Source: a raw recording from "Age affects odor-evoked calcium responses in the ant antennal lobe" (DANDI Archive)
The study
The authors image odour responses in the antennal lobe of living clonal raider ants (Ooceraea biroi) about two weeks old (nurse-like) or two months old (forager-like), to ask whether odour coding differs with age. Ants received five general odorants or two alarm pheromones at 3% or 48% in paraffin oil, or the solvent.

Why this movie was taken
It is one of many trials in that collection, not chosen for what it shows. A 60-day-old worker received 48% propionic acid, a general odorant, triggered from 2.4 to 7.4 s. GCaMP6s in Orco-positive olfactory sensory neurons reports calcium in their axons in the glomeruli. Two-photon imaging of the right antennal lobe; up lateral, right anterior, though the picture may be rotated or mirrored. Top: mean of four planes 25-70 µm deep; bottom: four planes 85-130 µm deep. Left: fluorescence; right: dF/F against the first three volumes (dark grey no change, brighter a rise, black a fall). 40 volumes, 1.21 s apart, 0-47.18 s; 0.385 µm per pixel. Only 8 of 33 planes are used, so some glomeruli are missed. Planes are aligned in x and y only: depth shifts can cause flicker or mottling, and bleaching slow dimming.

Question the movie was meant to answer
Does calcium in the glomeruli change around the odour stimulus in this older ant, and if so where, when and for how long?

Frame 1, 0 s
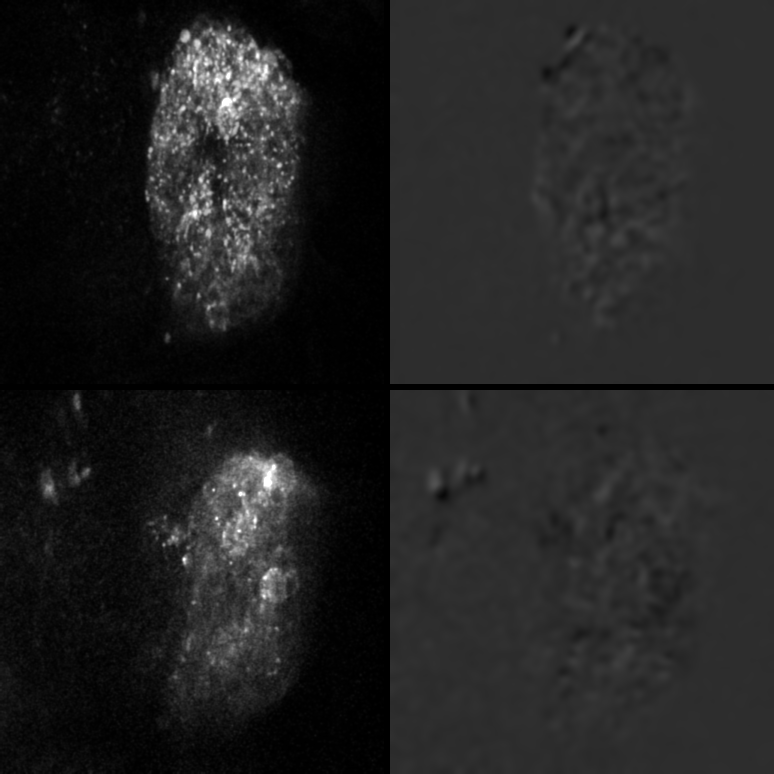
The antennal lobe is at rest before the odour, with its sensory axons holding low, steady calcium. It is the ant's first olfactory relay: olfactory sensory neurons send axons from the antenna into glomeruli, generally grouped by receptor type, where they contact projection neurons and local interneurons. Ants have unusually many glomeruli, around 500 in this species. Odour binding to receptor-Orco channels depolarises the neurons, spikes reach the terminals, and calcium enters as they release transmitter. GCaMP6s here reports only that presynaptic input, not the lobe's output.

Resting GCaMP6s outlines the lobe. The superficial planes are packed with bright puncta, probably axonal varicosities and terminals, while the deeper planes are dimmer and include a rounded, glomerulus-like patch near the anterior edge. Brightness at rest reflects expression and axon density as well as calcium, so it does not mark active glomeruli. The dF/F maps show only faint mottling, as expected because this volume belongs to the baseline; paired light and dark edges suggest slight tissue movement.

The test is which glomeruli propionic acid will recruit, and for how long. In other insects, many acids are sensed largely by ionotropic receptors without Orco, so the labelled response could be sparse, although 48% is a strong dose.

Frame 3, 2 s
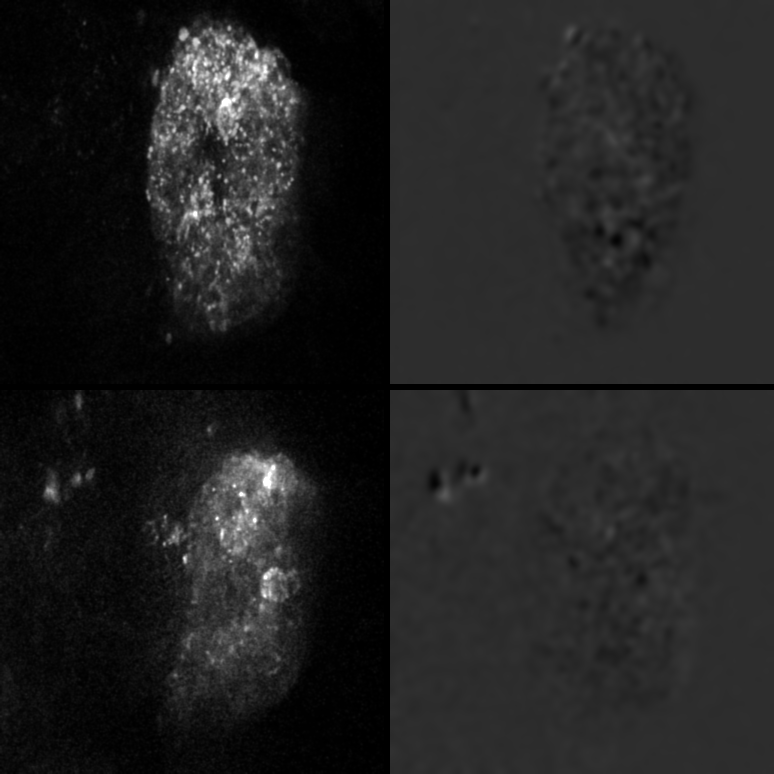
The sensory axons are still at rest, and no glomerulus has been recruited as the odour is triggered. This volume falls right at the 2.4 s trigger, and propionic acid must still travel to the antenna, cross the cuticle pores and open receptor channels before spikes reach the lobe. It is also the last of the three baseline volumes, so any very early response would be partly hidden in its own reference.

The one difference is a scatter of small dark spots toward the medial end of the superficial lobe. They are puncta-sized, mixed with lighter spots, and absent one volume earlier, so a slight depth shift moving bright varicosities out of the plane is likelier than a real fall in calcium. Inhibition would be expected to dim a whole glomerulus more evenly. The bright structures outside the deep lobe show similar light-dark pairs, which supports tissue movement. Together these give the noise level that an odour response must exceed.

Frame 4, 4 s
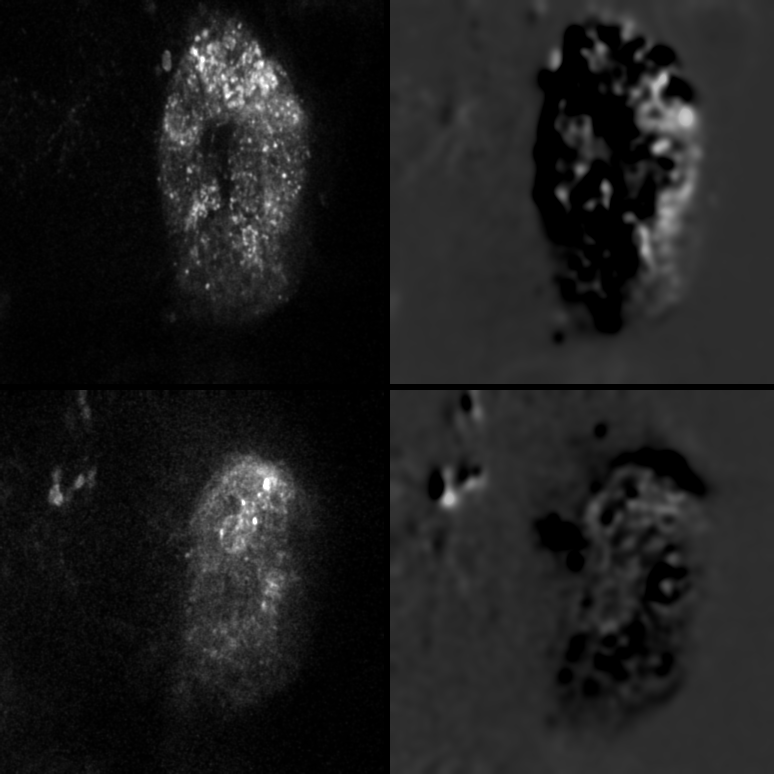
The whole brain has probably moved, and this displacement, not glomerular signalling, explains most of the sudden change. The lobe now sits about 2.5 µm further anterior, so dF/F falls along its posterior side and rises along its anterior rim in the superficial planes. The bright structures outside the deep lobe show matching dark-light pairs. The tissue also shifted in depth: the superficial section has a wider dark core, the rounded anterior patch in the deep planes has lost its outline, and the small cluster just posterior to the lobe has vanished.

A true calcium fall this broad is unlikely, because resting calcium is already low and GCaMP6s decays slowly. The cause may be contraction of antennal, pharyngeal or body muscles. Its timing, just over a second after the trigger, fits a reaction to strong acid vapour, and a repeat propionic acid trial in this ant moves in the same volume. That trial also moves before its trigger, however, so coincidence cannot be excluded. Axons may be responding too, yet no bright patch can be assigned confidently to a recruited glomerulus while the baseline refers to different tissue.

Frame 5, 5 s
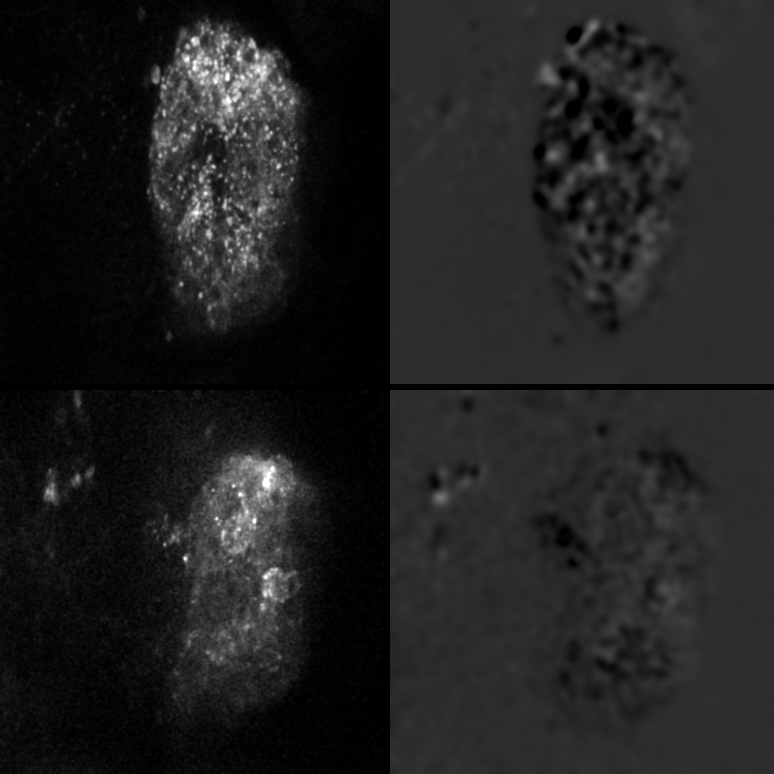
The brain has moved most of the way back, and with the odour still on, the sensory axons show no clear glomerular calcium rise. The deep planes regain the rounded, glomerulus-like patch at the anterior edge and the small cluster posterior to the lobe. The broad fall and anterior rim of apparent rise in the superficial dF/F have largely collapsed within one volume. That rapid reversal as the same structures return strongly supports displacement, probably a brief muscle contraction and relaxation, over a calcium signal.

What remains is puncta-sized light-dark mottling, strongest in the superficial posterior half, as expected if the axons have not settled at exactly their original depth. A faint, smoother pale area lies toward the anteromedial end of the superficial lobe. It could be weak odour-evoked input, but it overlaps the earlier motion rim, so it needs to persist or grow to count. Strong, widespread Orco-neuron recruitment is not evident in these planes so far; sparse or weak input could still be hidden.

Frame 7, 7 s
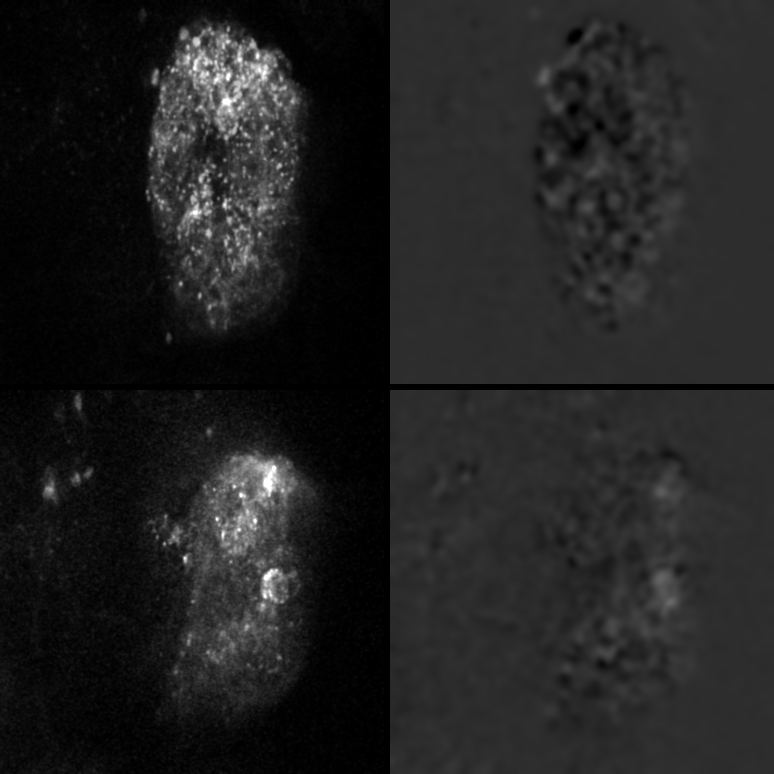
Sensory axons in a few deep glomeruli are probably taking up calcium, late in the odour pulse. While the motion mottling fades, two smooth dF/F patches emerge. The stronger fills the rounded, glomerulus-like structure at the anterior edge, rising from about 2% at 5 s to 6% at 6 s and 14% now; the weaker, about 7%, lies over the bright anterolateral neuropil. The rounded structure brightens across its whole outline while keeping the pattern of varicosities it had at rest. A rise filling a whole glomerulus is what shared input from one receptor type would produce, and neither patch has the strong paired dark edge expected from a simple sideways shift.

The brain is still settling, as the dark cluster posterior to the lobe fades. Returning to the resting depth would restore the resting brightness but would not by itself push a glomerulus above it, although a small overshoot in depth could add to the rise. The faint anteromedial superficial patch has persisted and looks rounder, so weak input there is possible. Recruitment nonetheless looks sparse. The late appearance could reflect odour delivery delay or masking by the earlier movement; persistence followed by decay after odour offset would support real signalling.

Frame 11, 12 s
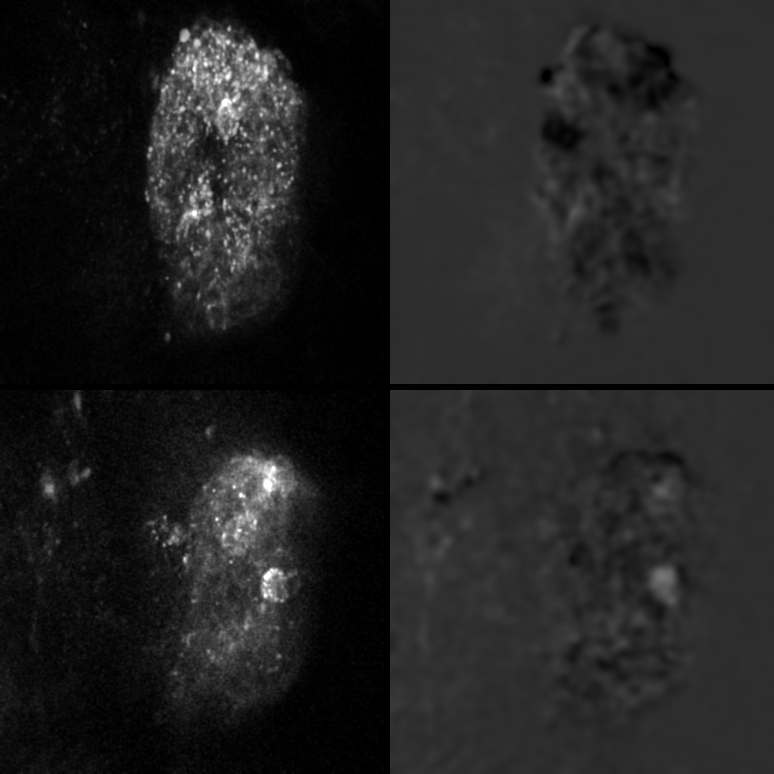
Sensory axons in the rounded glomerulus at the deep anterior edge probably carry odour-evoked calcium, which peaks about 2 s after the pulse ends and is now declining. The dF/F rise reaches about 22% near 10 s and eases to 16% by 12 s, while the varicosities keep their resting pattern, so brighter axons explain it better than different tissue. The weaker anterolateral patch peaks at about 10% at 8 s and has fallen to about 4%. Lingering acid vapour, continued receptor firing and GCaMP6s's slow decay could all prolong the signal.

Outside the lobe, a thin, branching process posterior to it in the deep planes brightens by about 80% between 7 and 8 s, then begins to fade. Nearby bright spots at the same level barely change, so calcium has probably risen in this labelled neurite, whose identity is unknown.

In the superficial planes, a glomerulus-sized posterolateral patch darkens from about 8 s and stays low. Suppressed spontaneous firing or presynaptic inhibition by local neurons could lower calcium this way. However, a broader anterolateral fall follows by 12 s as a bright spot at the posterior margin vanishes and light-dark pairs return outside the lobe, so renewed depth movement is at least partly responsible. The faint anteromedial rise has faded, leaving its origin unresolved.

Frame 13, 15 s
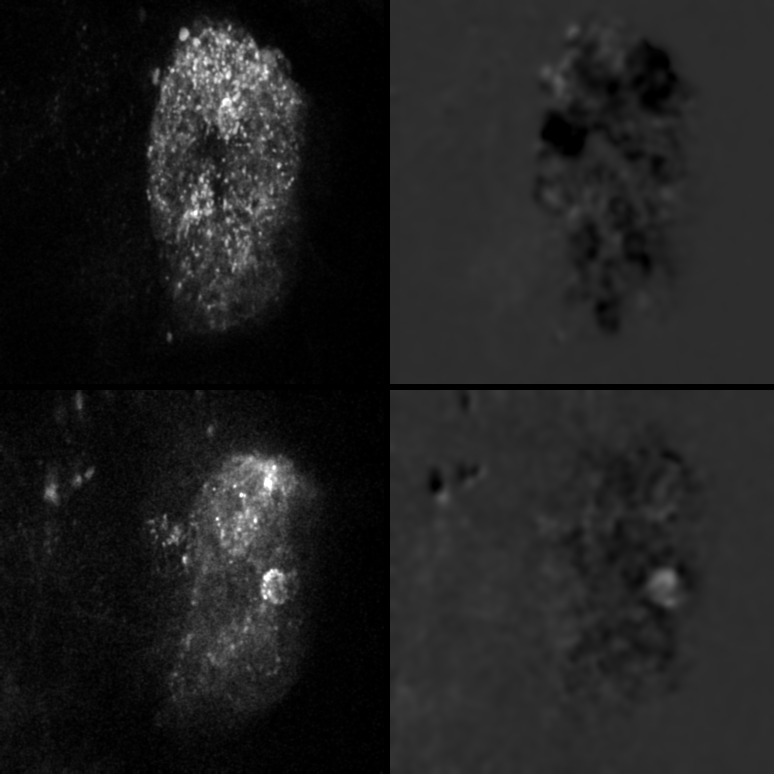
Axonal calcium in the rounded glomerulus at the deep anterior edge is declining but remains raised about 7 s after the pulse. The dF/F rise has eased from about 22% near 10 s to 12% now, while still filling the glomerulus's outline, as expected of input that outlasts the odour and then decays. The weaker anterolateral patch is only about 2% above rest at 13 s and below it by 15 s, so it has faded on a similar schedule, although tissue movement may hasten its loss. The thin process posterior to the lobe has also returned close to its brightness before the rise. Parallel decay in separate places is easier to explain by a shared stimulus than by one displacement.

In the superficial lobe, the posterolateral fall deepens into a compact, sharply bounded patch. The bright spot at the posterior margin returns meanwhile, which would fit suppressed firing or presynaptic inhibition in stationary tissue. Yet the puncta within that patch match their resting pattern less well than those of the lobe as a whole, so local displacement remains likely. The anterolateral fall also persists, while smaller dark areas appear medially. Light-dark pairs strengthen outside the deep lobe, so movement still contributes, and bleaching could add to the general dimming.

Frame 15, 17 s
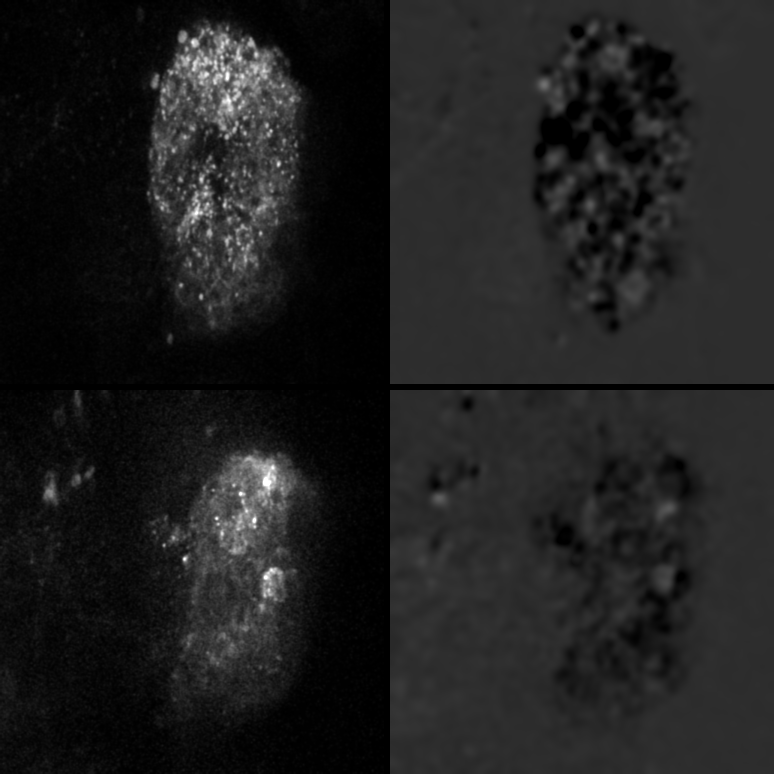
The brain has probably moved again, about 9 s after the pulse, so the abrupt loss of signal cannot be read as the end of an odour response. The rounded deep glomerulus loses its anterior and medial side within one volume: its raw outline is cut down, and its dF/F rise shrinks to a crescent edged by strong dark areas, then a small, weaker patch. Decaying axonal calcium would dim a glomerulus more evenly, whereas tissue leaving the imaged depth would clip it like this.

By 17 s the superficial lobe breaks into dark, puncta-sized mottling and the cluster posterior to the deep lobe dims, both echoing the first movement. The posterolateral fall now merges with this mottling, so inhibition there cannot be tested. A round pale patch also reappears near the superficial anteromedial end; its return with movement weakens my earlier suggestion of weak odour input there. What remains in the deep glomerulus is compatible with lingering calcium, but its time course is obscured.

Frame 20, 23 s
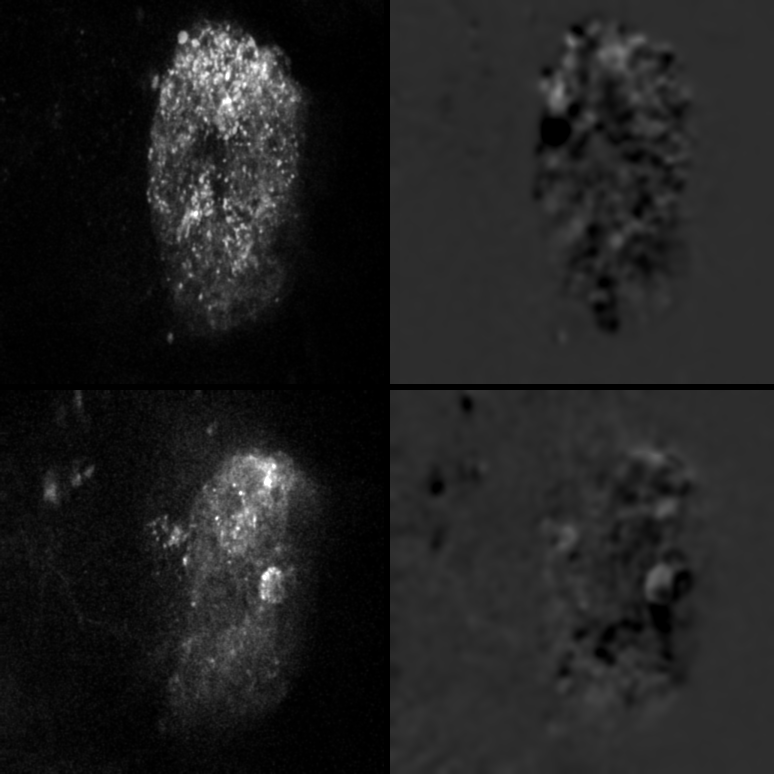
The brain partly settles after the second movement, then shifts again by 23 s, so the sensory axons' calcium is still hard to separate from tissue depth. Superficial mottling eases from about 19 s. At 23 s the cluster posterior to the deep lobe turns brighter than baseline, while a dark band abruptly crosses the medial deep lobe.

The rounded deep glomerulus recovers only partly, averaging about 5% above baseline at 19-22 s, roughly a quarter of its peak near 10 s. Partial recovery without new odour shows that movement caused some of its loss at 16 s; failure to return to the earlier level fits axonal calcium that has largely decayed. Dark borders on its anterior and medial sides mean displacement shapes what remains. A small bright patch lies between this glomerulus and the anterolateral neuropil. It sits about 10 µm medial to the earlier anterolateral rise and became conspicuous with the second movement, so it is probably shifted tissue rather than continued input; the anterolateral neuropil itself is now at or below baseline.

In the superficial lobe, the posterolateral fall stays round, uniform and sharply bounded as the mottling recedes, so it can be followed again. Suppressed firing or presynaptic inhibition remains plausible, though the pale patch beside it may mean a bright glomerulus has shifted.

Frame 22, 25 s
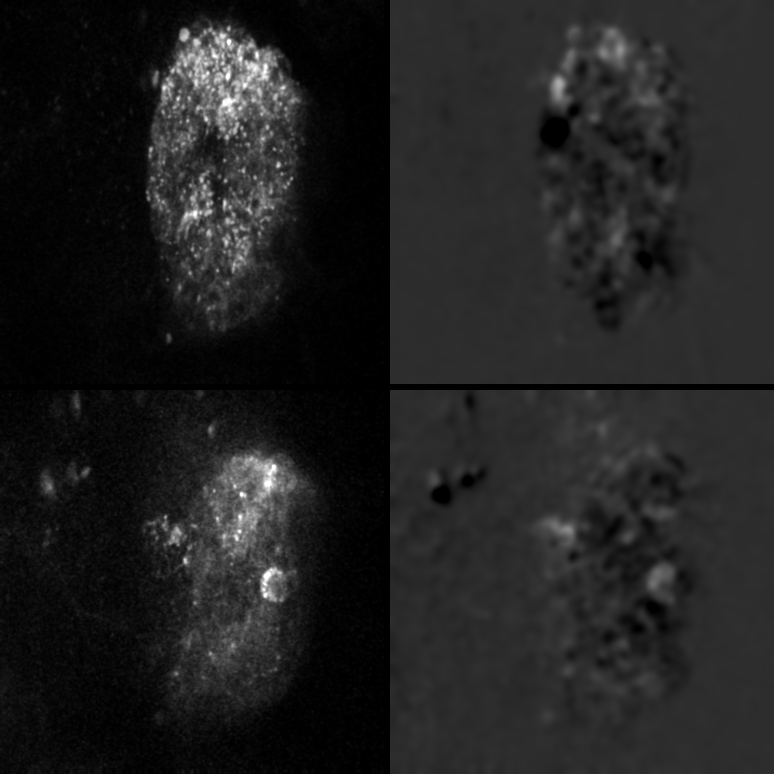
The brain continues its second shift to about 24 s and then partly relaxes, so most changes still follow tissue position rather than new sensory input. The dark medial band in the deep lobe deepens at 24 s and breaks up by 25 s, a reversal like that of the first movement. Structures outside the lobe keep changing: the posterior cluster stays above baseline while spots beyond it turn dark.

The rounded deep glomerulus is clipped anteriorly at 24 s, then regains a rounder dF/F rise of about 10% as its dark anterior border fades. Its axons form a bright rim around a dimmer core, as they already did at rest, so the ring is anatomy rather than a response. It probably reflects sensory terminals crowding the glomerulus's outer layer, as in hornets, where sensory axons innervate the outer rim (PMC5469875). Brightness then depends strongly on which part of the sphere is sectioned, so this swing within one volume, about 18 s after the pulse, is more likely position than renewed calcium entry.

The superficial posterolateral fall stays sharp, but the adjacent lateral pale patch brightens, favouring displacement over inhibition.

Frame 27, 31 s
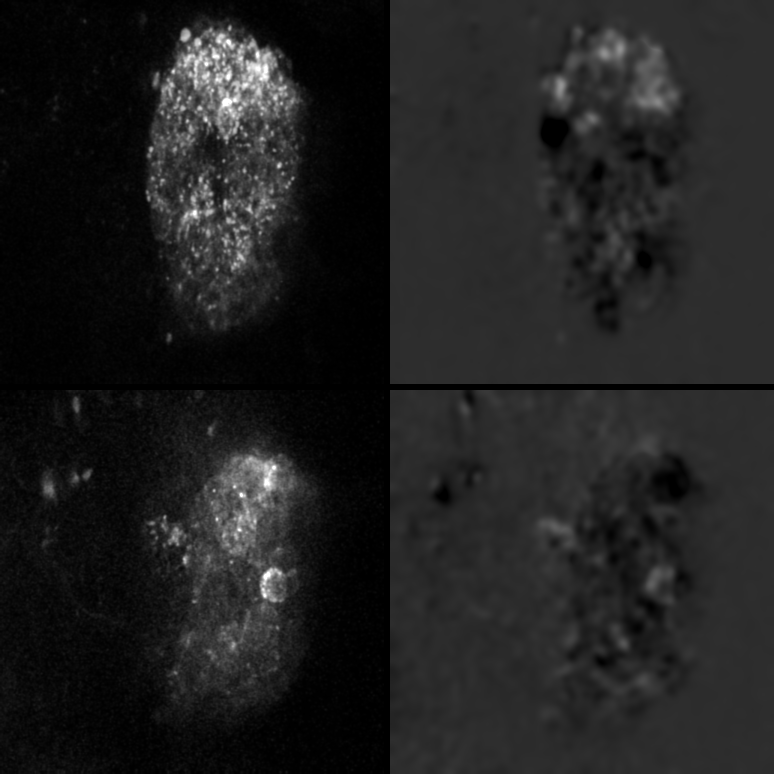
The anterolateral end of the lobe probably tilts or shifts slowly in depth, as its two levels change in opposite directions about 17-24 s after the pulse. The superficial anterolateral neuropil passes baseline at about 24 s and brightens steadily to almost 20% by 31 s, forming a smooth patch large enough to span several glomeruli, while the deep anterolateral neuropil darkens to a similar extent. Bright axon-rich tissue moving between imaged depths would produce this pairing. Delayed firing in superficial axons remains possible, but the same region earlier showed a fall, the change is a slow ramp rather than an abrupt onset, and no new odour was given. Persistence without the deep counterpart would be needed to favour firing.

The rounded deep glomerulus stays slightly above baseline, but its rise strengthens and weakens between about 3% and 10% in volumes about 1 s apart, faster than lingering GCaMP6s signal should vary, and its dark anterior border persists. Sustained axonal calcium there at this stage is therefore unproven. The superficial posterolateral fall remains sharp. Spots far posterior to the deep lobe stay below baseline and change little, so the brain is not moving as one rigid block.

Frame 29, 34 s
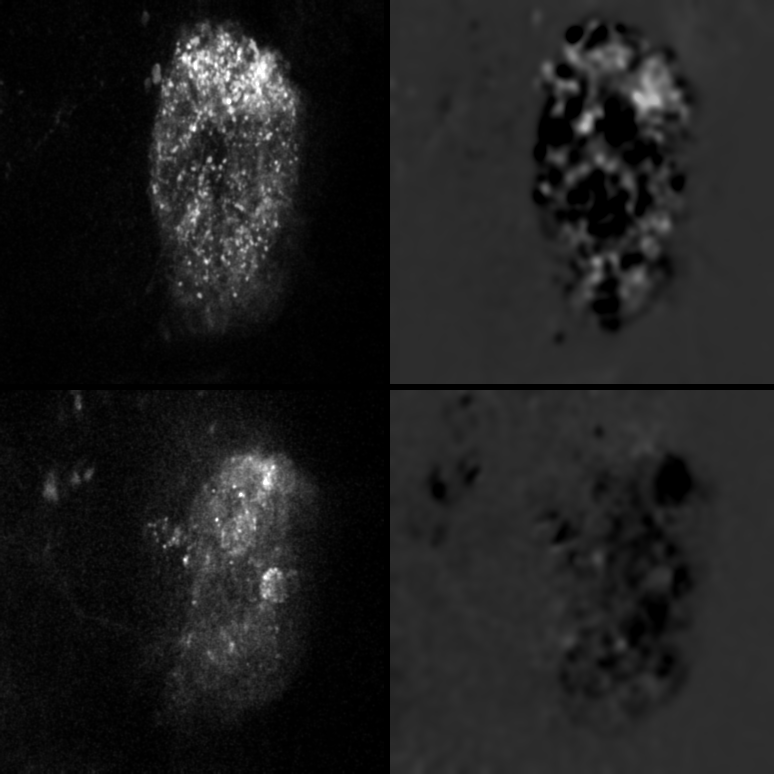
The brain probably moves a third time, about 27 s after the pulse, and this displacement overrides any signal in the sensory axons. Slight mottling begins along the superficial posterolateral edge at 33 s. Within one more volume the superficial lobe breaks into large dark areas between pale ones, while its raw puncta pattern changes and a bright central spot disappears. Calcium changes should not rearrange axonal varicosities, so a different depth is now being sampled.

The rounded deep glomerulus dims and its dF/F rise largely vanishes, as the cluster posterior to the lobe drops below baseline. Their joint loss favours a depth shift over decay of an odour response. The superficial posterolateral fall merges into the mottling, and the anteromedial pale area returns, as in the second movement. The opposite anterolateral changes persist at the two levels, supporting tissue displacement there too.

Movements recurring without new odour also weaken my suggestion that the first was a reaction to the acid.

